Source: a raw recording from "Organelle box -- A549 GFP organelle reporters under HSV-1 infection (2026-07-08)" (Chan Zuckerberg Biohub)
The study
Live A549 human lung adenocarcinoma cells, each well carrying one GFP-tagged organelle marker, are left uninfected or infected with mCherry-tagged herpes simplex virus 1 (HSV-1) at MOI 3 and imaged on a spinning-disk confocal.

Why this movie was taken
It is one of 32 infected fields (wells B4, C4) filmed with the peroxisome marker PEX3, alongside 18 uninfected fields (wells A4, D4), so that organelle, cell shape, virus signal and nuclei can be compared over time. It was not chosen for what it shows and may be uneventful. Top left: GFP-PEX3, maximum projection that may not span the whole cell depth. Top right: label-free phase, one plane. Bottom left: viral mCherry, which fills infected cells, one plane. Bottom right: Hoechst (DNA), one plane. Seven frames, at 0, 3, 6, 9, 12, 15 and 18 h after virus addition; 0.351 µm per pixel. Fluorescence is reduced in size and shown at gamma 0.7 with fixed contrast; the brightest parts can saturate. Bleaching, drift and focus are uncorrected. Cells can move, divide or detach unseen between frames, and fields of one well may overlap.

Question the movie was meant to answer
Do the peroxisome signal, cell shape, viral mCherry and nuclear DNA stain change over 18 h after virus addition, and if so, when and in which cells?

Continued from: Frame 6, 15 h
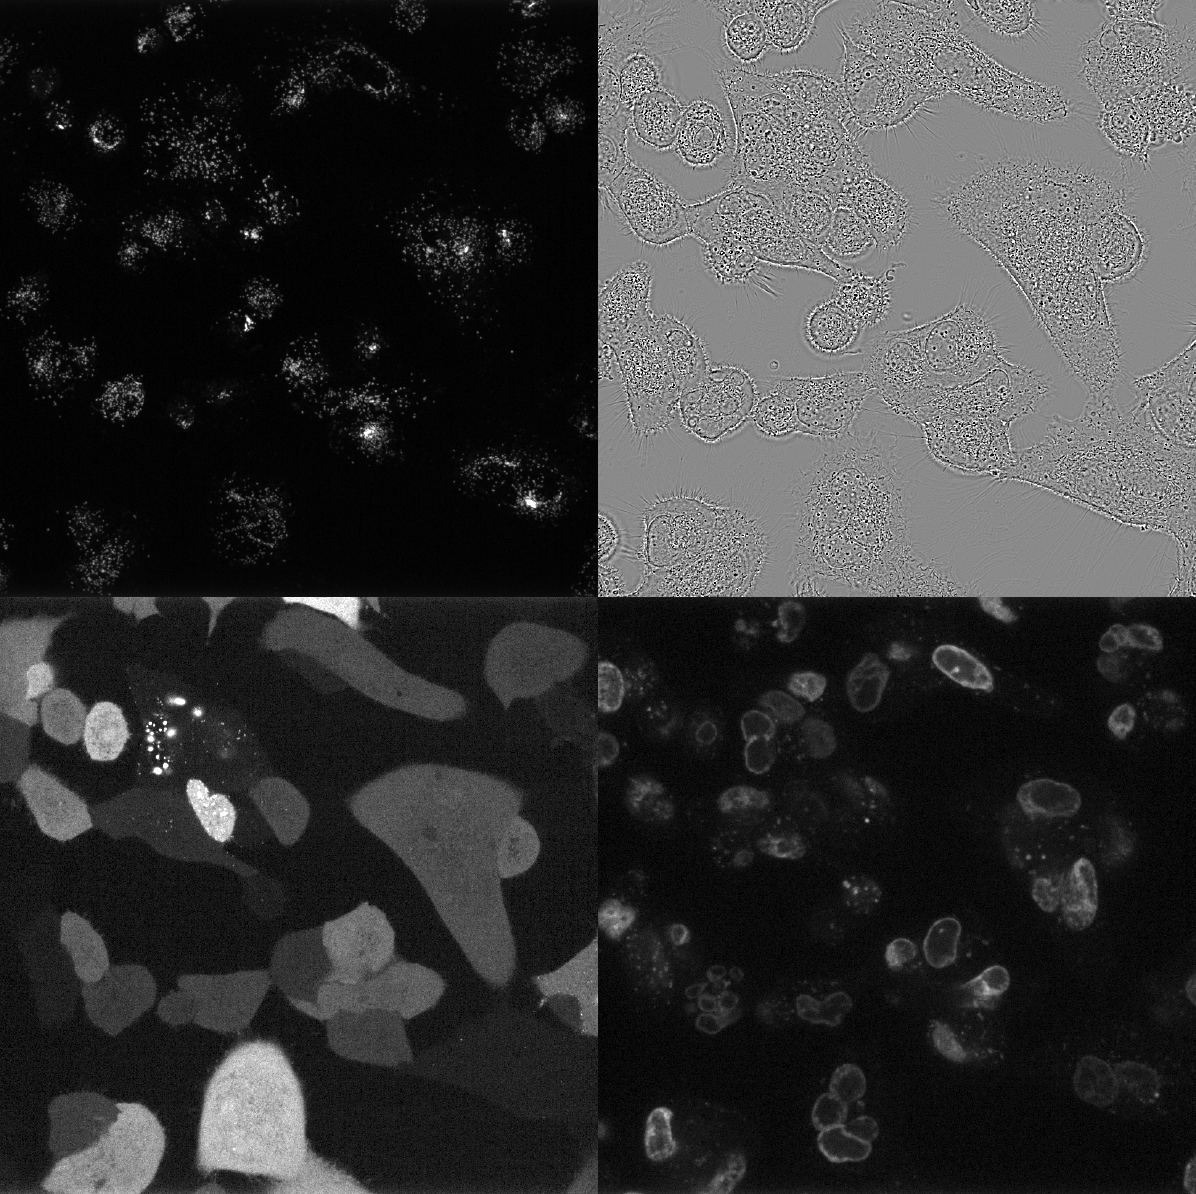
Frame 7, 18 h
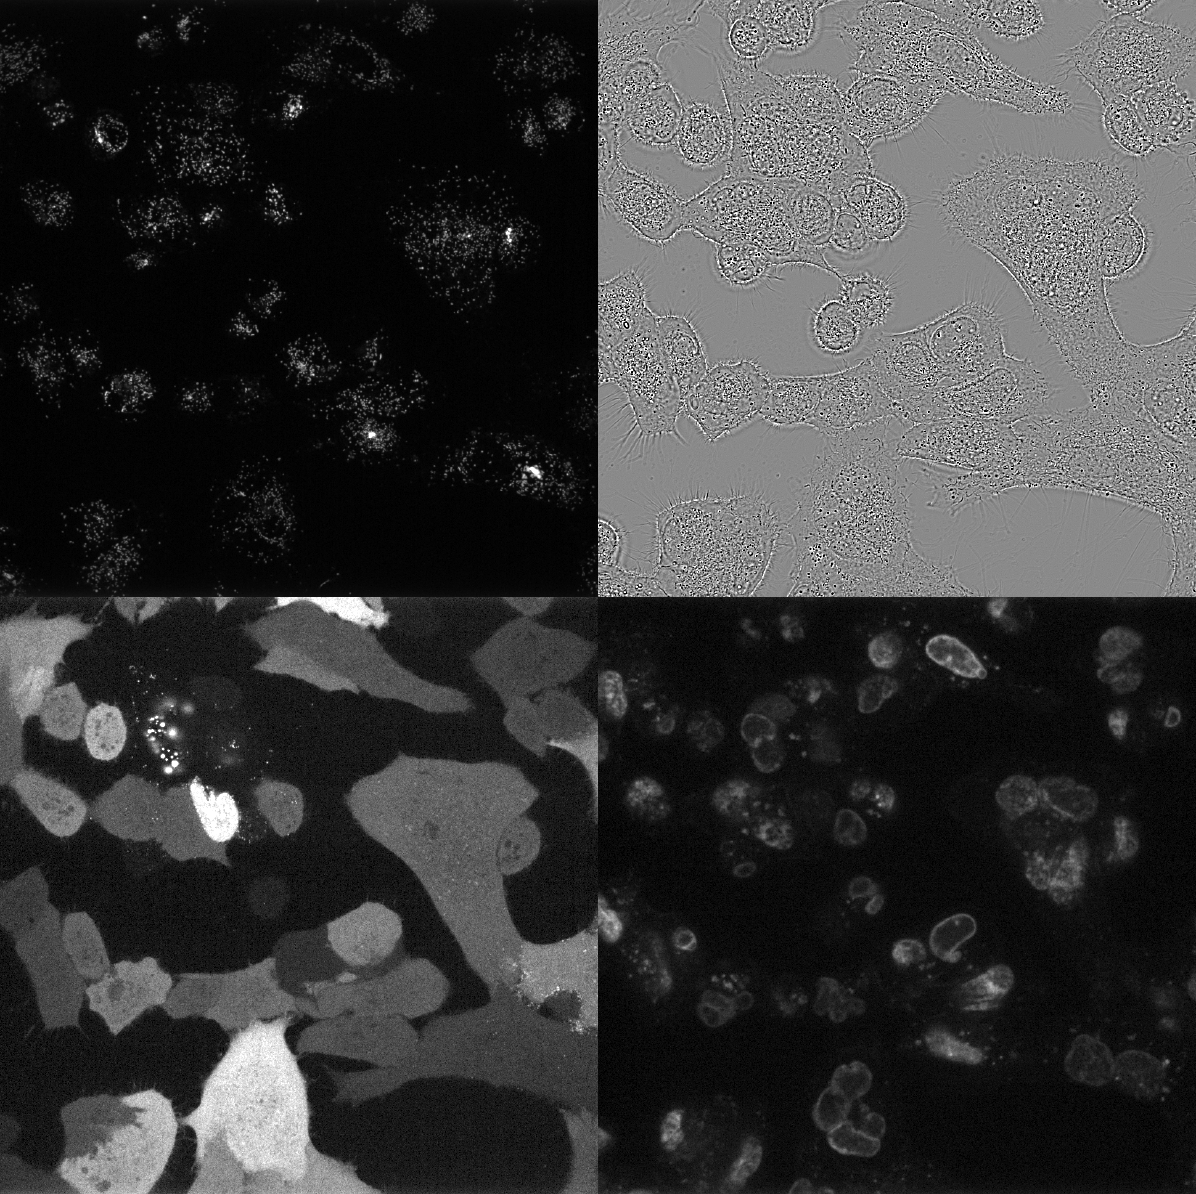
Infected cells keep accumulating viral product, and by 18 h most carry mCherry. The binucleate giant and the central-left cells brighten clearly, yet a rounded cell beside the elongated one is still barely above background, so onset remains unsynchronised.

Infected cells also still spread. The large lower cell, among the brightest, has extended to the central island, and the right-hand body now reaches the giant and the edge cell. Cells in contact mostly keep distinct mCherry levels, so fusion stays local rather than general; the right-hand neighbour now matches the body's level but retains its border.

Several compact positive cells have gained or enlarged round mCherry-free holes, probably vacuoles or lipid droplets, perhaps from stress. The dim upper body keeps its puncta but has lost much of its diffuse mCherry at its upper end, perhaps by leaking or thinning.

Rimmed nuclei persist in the lower and elongated cells, as expected if replication compartments still displace chromatin. Peroxisomes are more dispersed in the right-hand body, and total GFP-PEX3 is still only about 40% of its 0 h level. The uninfected fields keep theirs and stay flat and confluent, so both the PEX3 loss and the earlier retraction go with infection.

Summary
HSV-1 delivers its genome to the nucleus, where viral transcription and replication take over, while the A549 host cell keeps remodelling its adhesions and organelles. At 0-3 h the sheet was nearly confluent and mCherry was at background, though Hoechst had already faded. By 6 h cells had pulled in their margins, leaving retraction fibres, and one cell was faintly mCherry-positive. About a dozen cells clearly expressed the reporter at 9 h, two dozen at 12 h and thirty-five at 15 h, and most by 18 h. Neighbours started at different times, probably because they received different numbers of genomes or permitted expression at different rates; onset spread of more than 3 h is known for HSV-1 (PMC5671993). From 9 h, nuclei became hollow with Hoechst at the rim, and by 15 h this was seen across the field, consistent with replication compartments displacing host chromatin (PMC6832731). Cells formed islands, yet several infected cells spread again by 15-18 h. Between 6 and 12 h a group of neighbours apparently fused into one multinucleate body. Peroxisomes stayed as separate puncta, but total GFP-PEX3 fell to about 40% by 12 h and stayed there.

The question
Yes, all four change. Viral mCherry rises cell by cell from 6 to 18 h. Rimmed nuclei appear in some cells at 9 h and widely by 15 h; strong rims are uncommon in two uninfected fields, though blur hides many nuclei. General Hoechst dimming is also much stronger than in those fields, so bleaching alone does not explain it, although dye loading may differ between wells. Cells retract by 6 h, and bare area reaches about a fifth at 12-18 h, whereas the uninfected fields stay or become confluent. The retraction therefore goes with infection even though it began in mCherry-negative cells; a field from the other infected well retracted later. GFP-PEX3 falls in all three infected fields examined, while the uninfected fields hold or gain signal, so bleaching is not the main cause. Puncta dim and fewer are countable, but unspecified projection depth prevents a firm peroxisome number.

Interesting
1. Chromatin rims preceded detectable mCherry in the elongated cell (9 h) and probably the giant (6 h, though its nuclei may have been dim from the start). The reporter may lag nuclear takeover. I am moderately sure; imaging every 15 minutes and staining for ICP4 and ICP8 would test it.

2. GFP-PEX3 loss was unexpected, since HSV-1 is reported to increase peroxisome biogenesis (PMC9366835). Host shutoff, in which HSV-1 destroys host mRNA and host transcription declines (PMC7925104), probably starves the tagged protein of new synthesis. Rounding could hide some puncta, yet the flat giant dimmed too. The fall is clear, its cause is not; staining endogenous PEX14 and catalase, with and without a vhs-null virus, would separate reporter loss from peroxisome loss.

3. The right-hand body formed from at least three cells: separate at 6 h, inside one outline at 9 h with one part still mCherry-negative, evenly filled with pooled peroxisomes at 12 h. I am fairly confident this is fusion; multinucleate mCherry-filled bodies also occur in another field of this well. Most contacts kept their borders, so something local must permit it. Mixing cells carrying two different cytoplasmic dyes would test it.

4. The giant and the large lower cell extended while mCherry-positive. Infection may permit, or even promote, renewed adhesion after early contraction. The spreading is clear but its cause is not; staining paxillin and actin, with and without a replication inhibitor, would help.

